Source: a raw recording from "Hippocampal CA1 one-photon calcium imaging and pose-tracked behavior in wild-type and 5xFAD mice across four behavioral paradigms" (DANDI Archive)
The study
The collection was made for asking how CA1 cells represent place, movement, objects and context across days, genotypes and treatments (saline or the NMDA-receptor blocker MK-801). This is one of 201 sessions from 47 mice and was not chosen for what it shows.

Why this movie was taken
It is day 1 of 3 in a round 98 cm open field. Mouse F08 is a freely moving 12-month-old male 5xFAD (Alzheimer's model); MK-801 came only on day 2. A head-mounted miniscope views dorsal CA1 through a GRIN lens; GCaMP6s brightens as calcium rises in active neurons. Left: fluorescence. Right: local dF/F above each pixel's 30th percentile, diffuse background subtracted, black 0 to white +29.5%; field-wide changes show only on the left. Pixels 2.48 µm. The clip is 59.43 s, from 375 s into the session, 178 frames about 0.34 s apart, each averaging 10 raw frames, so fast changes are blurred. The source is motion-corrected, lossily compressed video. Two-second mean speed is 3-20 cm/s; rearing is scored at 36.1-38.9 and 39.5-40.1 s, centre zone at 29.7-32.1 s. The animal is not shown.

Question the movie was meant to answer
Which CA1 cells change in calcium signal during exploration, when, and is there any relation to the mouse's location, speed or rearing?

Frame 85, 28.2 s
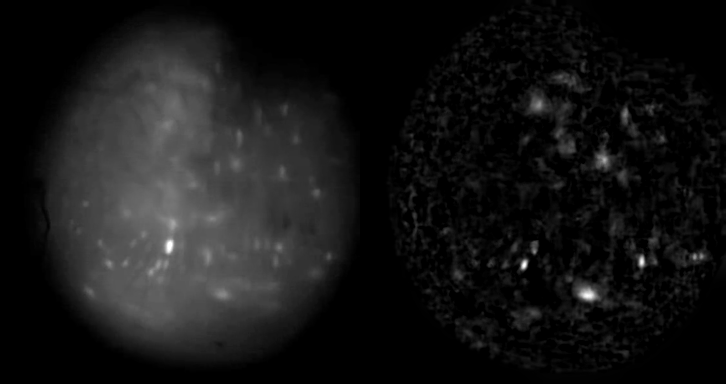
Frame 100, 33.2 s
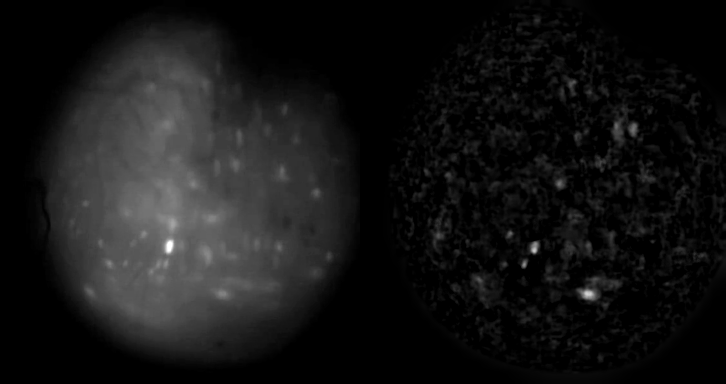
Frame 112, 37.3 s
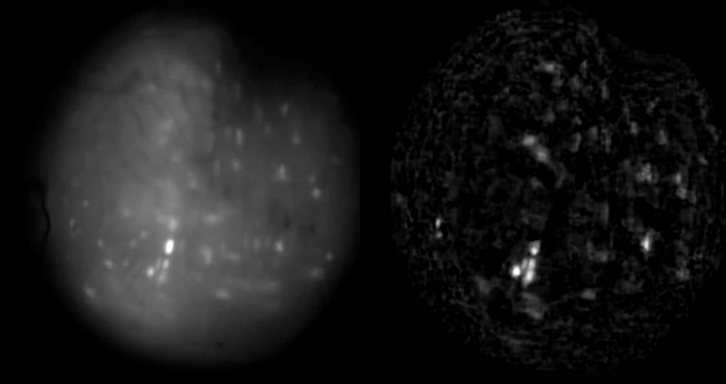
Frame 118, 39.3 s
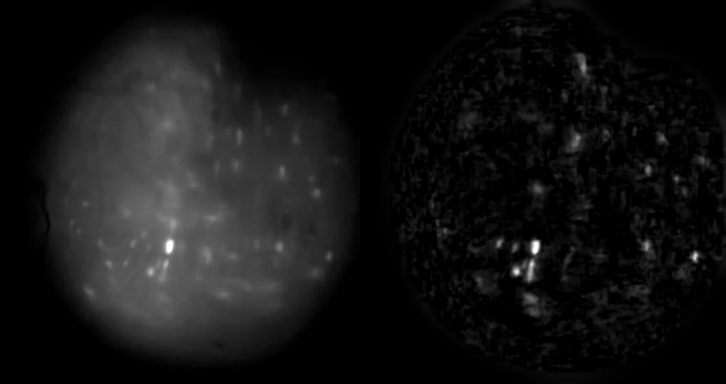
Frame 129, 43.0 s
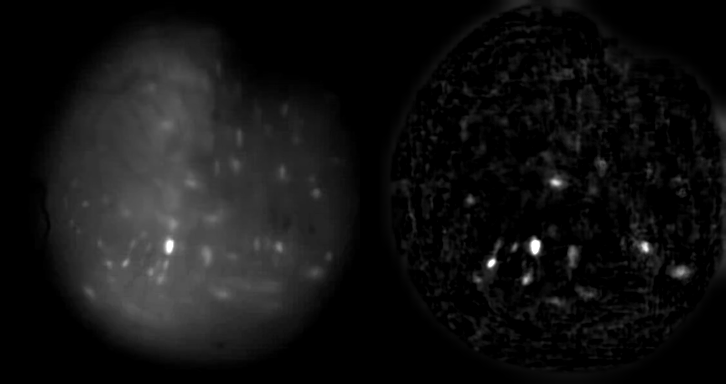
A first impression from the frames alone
Three or four widely separated sources are co-active at 28 s and again, at the same positions, at 47-49 s. Seen in frames: at 28.2-28.5 s the large source, the small cell below the round soma and the compact source beside the brightest cell are bright together, with a soft patch in the hazier tissue. At 47.3-49.0 s sources at the same three positions are bright together again, and at 47.7 s a hazier-tissue source lies where one of the weaker 28 s patches was. The notes described the 47.7 s sources as a broad one, a compact soma and a hazy one, without recognising them as the earlier set. They span much of the field, so local scatter cannot link them. The small cell also fires without the large source (7.1, 9.7, 15.8 and 19.5 s), and onset order differs between episodes, which suggests shared drive rather than one optical source. Inference: a recurring assembly, a shared place or a shared behavioural state. The raw field dims around 47.7 s and soft patches rose at 28.2 s, so a common focus state remains a serious alternative.

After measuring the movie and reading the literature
Three CA1 sources brighten together twice, possibly by chance
Three well-separated sources in the hippocampus of one exploring mouse brightened together at about 28 s and again at about 47 s, but among so many active sources such a repeat can be expected by chance, and the three were not linked during the rest of the minute or in a clip two days later.

The whole-session rate and the mouse's position, which the claim of an assembly needs, could not be examined. What follows concerns three sources in one minute of one mouse.

The first reader saw separated sources light up together at about 28 s and at 47-49 s. In both episodes the large lower source (A), the small cell below the round soma (B) and the compact source beside the brightest cell (C) rise, at positions agreeing to half a pixel and 156-293 um apart. The rises are in the untreated left panel, so background subtraction did not make them. The hazy fourth member is not one source: the main 28 s patch recurs near frame 157, and the 47 s patch is weak at 28 s.

A focus or motion event is unlikely. Residual shift stays within 0.15 px, and other sources' median change is near zero; 7 and 9 of 87 sources have onsets, the second at the 90th percentile for the clip. The field does dim in episode 2, and axial movement is untested. Averaging ten raw frames limits any reading of onset order.

Does repetition mean an assembly? Shifting each source independently leaves 23.7 +/- 10.3 far triples with two joint onsets; the clip has 20. Requiring correlations as high as this triple's leaves 1 against 0.2 expected, p 0.13. Alone, the triple reaches p 0.03, but it was chosen because it repeated. With the two episodes removed, correlations are -0.20, 0.39 and -0.21. So chance suffices. It is not proved: a planted control shows that the count would miss one real triple, and the clip has more strongly correlated pairs than independence gives (35 against 4.7), with an extreme triple elsewhere that follows a decay from clip start. A and C, r 0.73 with a third shared rise, are the strongest remnant.

Shared place is the natural biological rival. All three tend to be brighter off the wall (p 0.011-0.062), but only 5 of 88 sources pass that test, and zone and speed barely change the correlations. Speeds differ between episodes.

On day 3 sources at the three positions had no joint onset and no correlation; one clip, after MK-801 and with C nearly silent, is weak evidence.

The record reports no such result, and the dataset paper was not found. Nearest is PMC12517686 on synchronous CA1 ensembles in exploration; PMC12933062 and PMC9744181 make distant, place-sharing or centre-sensitive cells ordinary. Nothing new is left beyond the two coincidences.

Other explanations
1. Shared place or zone tuning, chiefly A and C (about 0.22, untested properly: position and heading not available). For: brighter off the wall (A p 0.062, B 0.022, C 0.011); episode 1 starts close to the recorded wall-to-middle crossing at 27.5 s. Against: 5 of 88 sources pass p<0.05, about the chance number, and zone, speed and brightness regression hardly changes r (0.34, 0.70, 0.25); no day-3 zone effect (p 0.21, 0.84, 0.33). 
2. Shared speed state (about 0.03): speed 10-11 cm/s in episode 1, 3-4 in episode 2; r with speed 0.01, -0.31, -0.24. No scored rearing in either. 
3. True recurring assembly (about 0.05): no coupling outside the episodes for AB and BC; two joint events cannot establish it. 
4. Focus, motion, brightness, scatter or display (about 0.05). Against: no displacement, no field-wide rise, large separation, different time courses, rises in the untreated panel. For: the raw field does dim during the second episode, sources correlate weakly negatively with brightness (-0.26, -0.38, -0.26), and about a fifth of other sources rose by more than 2 grey levels (about as many fell). Axial shifts cannot be measured directly.

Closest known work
Nearest: PMC12517686 (opened, passages): synchronous CA1 ensembles in novel exploration. Same: groups of CA1 cells co-active in exploration. Differs: voltage imaging, about 25 ms synchrony, against seconds-long calcium overlap here. 
PMC12933062 (opened, passages): CA1 place cells in freely foraging mice show no topography, so distant cells may share a field. Differs: two-photon, measured fields. 
PMC9744181 (opened, passages): one-photon CA1 imaging in a novel open field; most cells sensitive to centre location or mobility, most centre cells anticipatory. Differs: single-cell tuning, no 5xFAD. 
PMC12405281 (opened, passages): one-photon CA1 imaging in 5xFAD. Differs: fear conditioning, network-spike summary. 
PMC8775446 (abstract only): CA1 place-cell tuning by miniscope. 
Left as new: nothing established.

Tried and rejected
Tests that could not be run: joint-event rate over the whole session, and position and heading at the two times; only one minute and zone/speed summaries are available. 
First source list assigned C to a neighbour at (165,264), so ABC numbers of a check are discarded. A permissive detector (411-495 onsets) found no excess of triples and ABC joint counts unremarkable (p 0.76 raw, 0.999 regressed); it was too loose, and a stricter one (104 onsets) was used. Planted control: 12 planted members raise the count from 34 +/- 12 to 55 +/- 20, but 3 members are invisible (33.8), so the count cannot exclude one real triple. Other mice: F35 wild-type 0 triples against 1.0; F14 1546 against 1088 (0 of 40 shifts), not pursued. 
Processing: 10-frame averaging hides fast order and could merge brief events; background subtraction and clipping at zero are excluded as causes, since the rises and correlations are in the untreated left panel. The one-minute excerpt leaves two events and invites selection.

